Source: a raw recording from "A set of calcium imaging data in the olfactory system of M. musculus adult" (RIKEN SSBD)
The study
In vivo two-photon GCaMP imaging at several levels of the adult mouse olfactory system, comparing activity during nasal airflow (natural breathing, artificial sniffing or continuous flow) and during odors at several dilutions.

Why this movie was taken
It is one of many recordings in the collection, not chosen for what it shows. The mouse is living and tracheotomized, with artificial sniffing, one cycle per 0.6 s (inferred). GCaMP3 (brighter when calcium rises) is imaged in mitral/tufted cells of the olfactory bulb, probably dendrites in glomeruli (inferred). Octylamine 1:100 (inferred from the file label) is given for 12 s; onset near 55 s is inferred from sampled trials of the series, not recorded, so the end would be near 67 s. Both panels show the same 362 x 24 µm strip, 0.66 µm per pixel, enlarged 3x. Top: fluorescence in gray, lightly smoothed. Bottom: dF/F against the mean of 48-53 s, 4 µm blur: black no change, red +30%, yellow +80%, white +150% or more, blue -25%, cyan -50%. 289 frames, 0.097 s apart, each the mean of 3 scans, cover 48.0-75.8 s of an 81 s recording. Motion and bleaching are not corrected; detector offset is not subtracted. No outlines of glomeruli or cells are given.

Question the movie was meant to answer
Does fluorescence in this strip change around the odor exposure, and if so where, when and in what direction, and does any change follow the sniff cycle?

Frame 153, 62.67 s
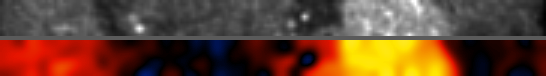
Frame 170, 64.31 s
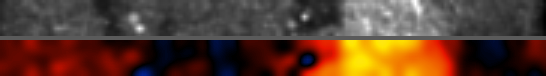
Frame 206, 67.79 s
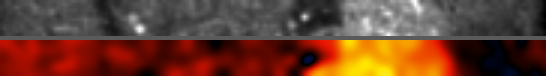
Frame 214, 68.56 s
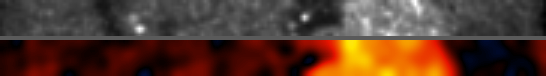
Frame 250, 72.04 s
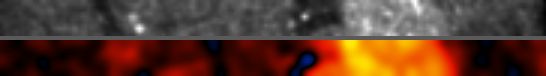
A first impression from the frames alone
A brief rise about 12 s after odor onset, in tufts that barely responded during odor. Between 67.1 and 67.7 s calcium rises from about 2% to 15% between the gaps, and the second glomerulus doubles to about 20%; both ease within about a second. The first glomerulus does not join, so it is not a general brightness change. The tufts were slightly below reference early in the odor, so release from inhibition is plausible. A valve-switch pressure pulse or residual odor in the line is an alternative. According to the notes, three other trials of this strip show it 12.1-12.6 s after onset.

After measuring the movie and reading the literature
One smell-center patch brightens as odor should end
In all four recordings of one strip of one mouse's olfactory bulb, a patch of output-cell branches that dims slightly when a strong odor arrives brightens about 12 seconds later, when the odor should end, and stays brighter to the end of the movie, while a neighboring patch gives only a brief blip.

Some needed tests could not be run: no movie varies odor duration, switches a blank, or records the valve, and sensory input was not imaged. What follows is a firm observation with an inferred cause, in one strip.

The strip shows mitral and tufted cell dendrites during octylamine, stated to last 12 s. The right glomerulus responds at once and is back to baseline in about 4 s; the left rises and fades; a third starts late and persists. Between two gaps lies a patch that hardly responds. The claim was that this patch, and a little of the left glomerulus, brightens briefly about 12 s after onset.

The brightening is real in 4 of 4 movies. In the main one the patch goes from about 7% to 21% above baseline. Its step is 1.6 to 2.3 times the largest at placebo times in the same movie, and it is the largest change of the patch in the four-trial mean. The columns that dim at odor onset rise most at offset. In-plane shift is 0.15 pixel or less and a whole pixel would fake under 1%. Axial movement is untestable in one plane, and the bright dots are not decisive.

'Brief' is wrong for this patch. It stays at 11% or more until the excerpt ends, about eight seconds later, in 4 of 4, although a slow ramp explains part of that. Only the left glomerulus gives a brief event, 12.38-12.46 s after onset; it clears its noise once the decay is removed, but only barely by plain steps in two trials. The right glomerulus takes no part.

An odor-OFF response fits best. Release from suppression is only part of it, since the patch was already slightly above baseline before the step, so rebound or new drive is needed. Bulb and receptor origins cannot be separated. A pressure pulse fits the patch poorly: it falls at the onset switch and its later rise outlasts a pulse. A pulse or odor surge stays possible for the left bump. A band beside the first glomerulus drops at offset but recovers, so it gives weak support that odor ended.

Frame averaging and display blur could soften timing but not create a lasting step.

The source paper could not be reached. OFF responses are known in juxtaglomerular cells with duration controls (PMC3578271), in mitral cells (PMC4219419) and, nearest, in mitral/tufted glomerular dendrites, with rebound and persistence (PMC13066794). What is left is one example with paced sniffing, making sniff bursts (PMC3610170) an unlikely cause, and a sustained and a transient form side by side.

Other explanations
1. Receptor-level release: at 1:100 the odor antagonises, inhibits or blocks sensory neurons, which recover as concentration falls. FOR: high concentration; the first glomerulus returns to baseline by about 4 s and stays there although odor presumably continues. AGAINST: nothing decisive; input not imaged. About 30%; still an OFF response.
2. Valve-switch pressure or flow pulse. FOR: occurs near the expected switch; the study concerns airflow; no blank was available. AGAINST: the middle patch falls at the onset switch in 4 of 4; its offset rise outlasts a pulse; the third glomerulus, with the strongest sniff rhythm, has no consistent step (-0.04, +0.11, +0.18, +0.04) and similar sniff amplitude before and after (0.126, 0.143). About 10% for the middle step, 20% for the left bump. A lasting change of flow at the switch is less well excluded.
3. Odor surge or residual low odor at switching. FOR: low concentration could excite a glomerulus suppressed at high; a surge could make the left bump. AGAINST: no bump in the first glomerulus, though it may be adapted. About 10%.
4. Long-delayed response to onset. FOR: duration never varied; the third glomerulus responds late. AGAINST: a sharp step on a slow ramp at the stated 12 s. About 5-8%.
5. Motion, focus, scatter or gain. In-plane shift was <=0.15 px in 4 of 4; even a 1-px shift would fake at most 0.006 in the middle mean. Patches change differently. Axial movement cannot be tested in a single plane and the dots are not decisive. About 3%; slow drift may add to the late creep.

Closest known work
Nearest: PMC13066794 (opened in passages): two-photon mitral/tufted dendrite imaging in mouse glomeruli (Thy1-GCaMP6f), 5-s odors; OFF responses anticorrelated with ON responses, odor information persisting through the inter-trial interval, and mention of rebound excitation of glomeruli suppressed during odor. Same compartment and same sign pattern for the middle patch. Differs: other odors and indicator, passive odor presentation, population analysis. Left as new: only this octylamine example under stated artificial sniffing, and a brief OFF bump in a glomerulus that is still excited.
PMC3578271 (opened): juxtaglomerular calcium OFF responses that shift with odor duration, the control missing here; other cells, transient.
PMC4219419 (opened): mitral cells occasionally show off-responses, citing earlier work.
PMC3610170 (opened): apparent offset responses in awake mice can come from sniff bursts; here the sniff rhythm is regular.
PMC8127944 (opened): includes 1 s after the plume because of tufted-cell rebound after inhibition.
PMC8369031 (opened): no match for the words searched.
Not opened: PMC8059884, PMC4585128.

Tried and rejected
Duplicate frames and saturation: none that matter overall. In-plane motion, now measured in all four trials: too small. Scattered light from the third glomerulus: it changes by -0.04, +0.11, +0.18, +0.04 while the middle steps alike: rejected. Continuation of the slow ramp: cannot make the step, but contributes to the plateau. Global brightness: rejected, since patches move differently. My earlier statement that fixed dots do not brighten together is withdrawn: in trials 17 and 18 both boxes rise slightly, and one lies within the responding patch. Projection and averaging: each frame is the mean of 3 scans and the dF/F panel is blurred, but I measured the gray panel; averaging can blur timing by about 0.1 s and cannot make a lasting step. Sniff aliasing is unlikely, as about 6 frames cover each 0.604-s cycle and the step survives one- and two-cycle means. The excerpt ends at 75.8 s, so how long the rise lasts is unknown. Lock to onset versus valve clock: left bump 12.42 s +/- 0.03 after onset, but onset is itself at a constant sniff phase; middle change-points are 12.0, 11.85, 12.1, 12.55 s after onset, or 67.33, 67.02, 67.13, 67.24 s on the clock: undecided.

